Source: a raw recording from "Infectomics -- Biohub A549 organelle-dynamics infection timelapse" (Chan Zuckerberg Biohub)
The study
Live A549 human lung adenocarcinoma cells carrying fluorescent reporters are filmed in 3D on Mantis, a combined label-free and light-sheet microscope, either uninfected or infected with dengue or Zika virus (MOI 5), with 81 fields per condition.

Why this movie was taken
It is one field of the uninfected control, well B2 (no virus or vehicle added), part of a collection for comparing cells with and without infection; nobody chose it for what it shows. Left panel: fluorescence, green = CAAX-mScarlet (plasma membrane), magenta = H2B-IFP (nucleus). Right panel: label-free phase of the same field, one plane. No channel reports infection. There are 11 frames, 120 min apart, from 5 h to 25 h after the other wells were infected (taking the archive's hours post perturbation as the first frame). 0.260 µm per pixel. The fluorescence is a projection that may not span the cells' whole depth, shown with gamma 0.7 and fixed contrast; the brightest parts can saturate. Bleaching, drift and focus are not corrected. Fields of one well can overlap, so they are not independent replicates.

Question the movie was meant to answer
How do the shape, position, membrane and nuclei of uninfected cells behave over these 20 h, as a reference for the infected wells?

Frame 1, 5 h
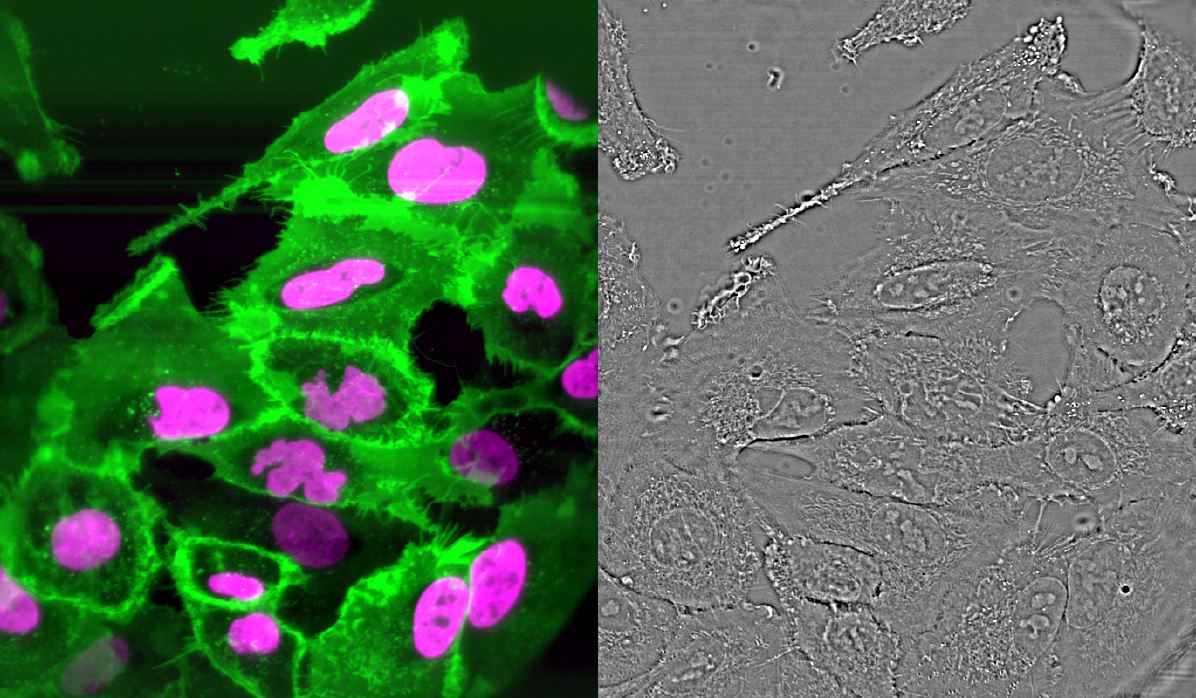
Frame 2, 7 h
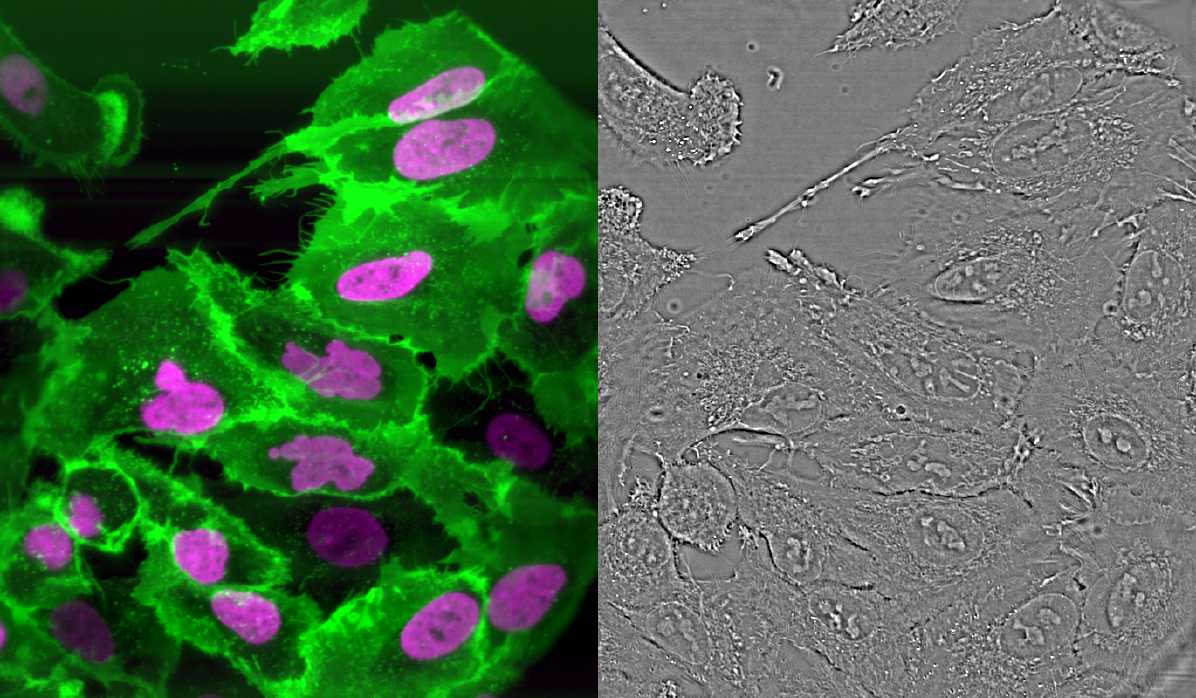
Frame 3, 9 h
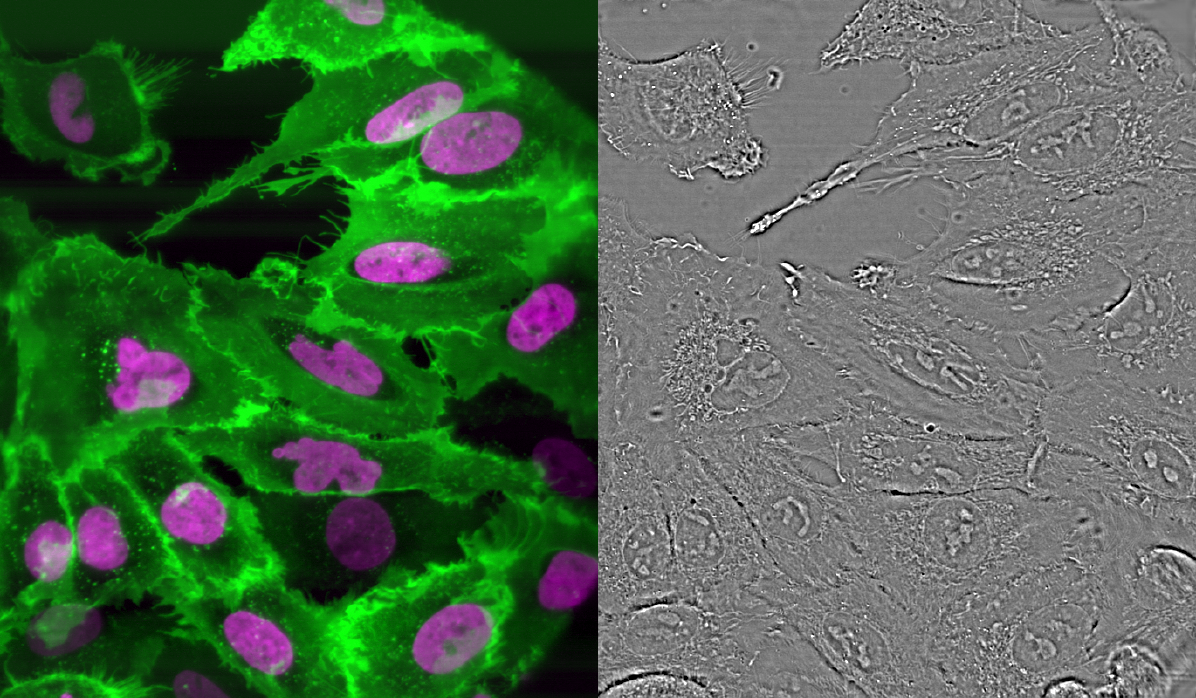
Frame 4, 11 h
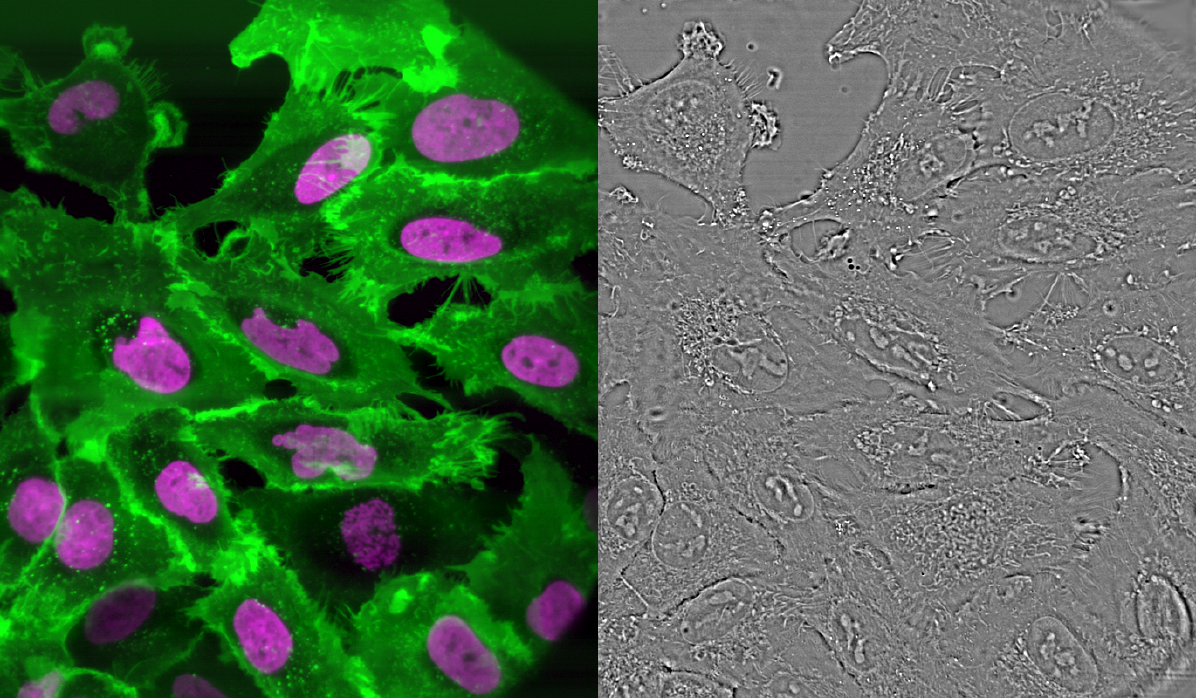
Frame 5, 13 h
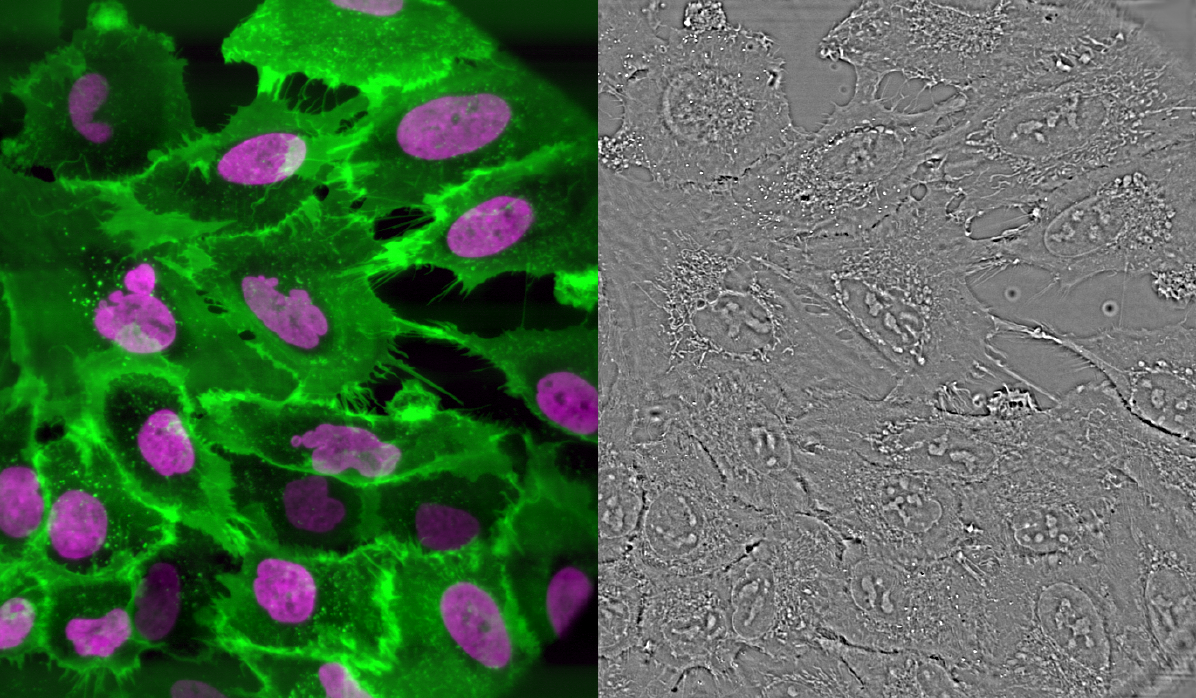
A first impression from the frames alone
A nuclear bud narrows and widens at its neck for about 18 h without clear release. The nucleus is indented at 5 h and has a distinct bud by 7 h. The neck is narrow at 13, 17 and 25 h and broader at 15, 21 and 23 h, with an almost detached look at 19 h and a tiny H2B-positive body nearby at 23 h. A long-lived bud that repeatedly approaches separation in interphase, in a cell that never shows mitotic condensation, is unusual. It implies a persistent weak site in the lamina or a recurring local force. Rotation of the bud relative to the projection could mimic changes in neck width.

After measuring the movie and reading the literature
A 'nuclear bud' is probably a separate large micronucleus
In one uninfected cell, what looks like a bud repeatedly almost pinching off the nucleus is probably a separate, smaller nucleus-like body that was already there in the first frame and shifts against the main one.

The tests that would settle this, a 3D volume, an envelope marker and minute-scale frames, cannot be run on this file. One supporting test came out mostly against me: if two bodies were stacked, their H2B should add where they overlap, and a systematic check found that in only 1 of 10 unsaturated frames (23 h).

The first reader saw a nuclear bud form by 7 h and then narrow and widen at its neck. The H2B outline does change: in the 7 of 11 frames that could be measured, the junction is 5.5-7.0 µm wide at 7, 13, 15 and 21 h and 2.3-3.9 µm at 17, 19 and 25 h.

The phase panel shows something the H2B projection hides. In 10 of 11 frames, by eye, the 'bud' is a rounded compartment without visible nucleoli, divided from the nucleus by a bright line resembling the nuclear envelope. It is there at 5 h, where saturated H2B shows only a dent. In five parallel cuts across the junction, the weakest cut per frame (154-173) exceeds that of 5 of 5 waists of lobed or hourglass nuclei (113-153), though the closest pair differs by one grey level and 25 h is too soft to count as a line. Against random chords, 8 of 11 frames pass outright; 5 and 25 h fail and 7 h is marginal. At 17, 19 and 25 h a dark H2B gap also runs along most of the junction, except at one corner. Area (46-60 µm2) and H2B share (17-22 %) show no trend. The tiny body at 23 h belongs to small bodies at that edge since 5 h.

The projection could by itself turn two touching bodies into a bud with a variable neck. The best reading, about 78 %, is therefore a large micronucleus or small second nucleus that predates the film. Seen: a boundary line, a gap, a stable size. Untested: complete separation, a thin tether, mitotic origin, any force or weak lamina. A folded lobe connected outside the phase plane remains the main rival, about 16 %.

This is one cell. One of five other movies shows a second persistent body with a line beside its nucleus (B2_007005, 11 of 11 frames by eye), in the same well, so frequency is unknown. Micronuclei that persist unaltered through interphase are already documented (PMC7502055); stalked interphase buds are a different, fast process (PMC3206950). The archive has no paper. What remains is an ordinary example and a caution about reading H2B projections alone.

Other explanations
1. Nuclear lobe behind a deep fold, connected to the nucleus outside the phase plane. For: two neighbours are strongly lobed; overlap brightening is mostly missing; a corner stays in contact. Against: the line spans the junction in 10 of 11 frames by eye and H2B gaps appear at 17, 19 and 25 h. About 16 %.
2. Bud of one nucleus whose neck actively narrows and widens (first reader). Against: the line also crosses the junction in the frames where it looks broadest, and no formation was filmed. About 5 %.
3. Nucleus of another cell. Against: it stays with this nucleus for 20 h and no CAAX border outlines it. About 1 %.
4. Within the main explanation, a thin chromatin stalk may remain. For: the brightest connecting path keeps 0.88, 0.91 and 0.64 of the dimmer body's level at 17, 19 and 25 h. Blur and local overlap would give the same.
5. Display artefact: saturation explains the featureless H2B image at 5 h only.

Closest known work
Nearest: PMC7502055 (opened at passages). HeLa H2B-GFP filmed up to 96 h after etoposide; most micronuclei persist unaltered, and persistence through interphase is said to be shown by many studies. Same: a stable H2B body through interphase. Differs: treated HeLa, no phase view of the boundary. Left as new: only an A549 example with phase and H2B side by side.
PMC3206950 (opened at passages): interphase buds in COLO 320DM joined by a chromatin stalk, formed with cytoplasmic blebs within minutes. Differs: no formation or bleb is seen here.
PMC9968706 (not opened; abstract opening): most micronuclei persist for several cycles or reincorporate.
PMC8834579 (opened at passages): review treating micronuclei (own envelope) and nuclear blebs as separate classes.
PMC9894866 (opened at passages): its 'tethering' is cGAS to nucleosomes; not relevant.

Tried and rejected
Overlap additivity: hand-picked peaks favoured stacking at 11 and 23 h but not 9 h; the systematic version kept only 23 h, 1 of 10, so it is no longer used as main evidence. Watershed neck width failed at 5, 9, 11 and 23 h. Automatic septum peak chose the wrong feature at 23 h. Path test failed at 5 h (null includes the bright rim, endpoint off) and 25 h (phase soft). All endpoints were placed by hand, and the parallel-cut test takes a maximum in a window, so granular cytoplasm can also score: its 25 h pass (minimum 156) is not taken as a line. Controls are 5 waists in at most 4 nuclei. H2B levels are approximate, after undoing gamma 0.7. The projection rule is unknown, so overlap brightness cannot be predicted exactly.

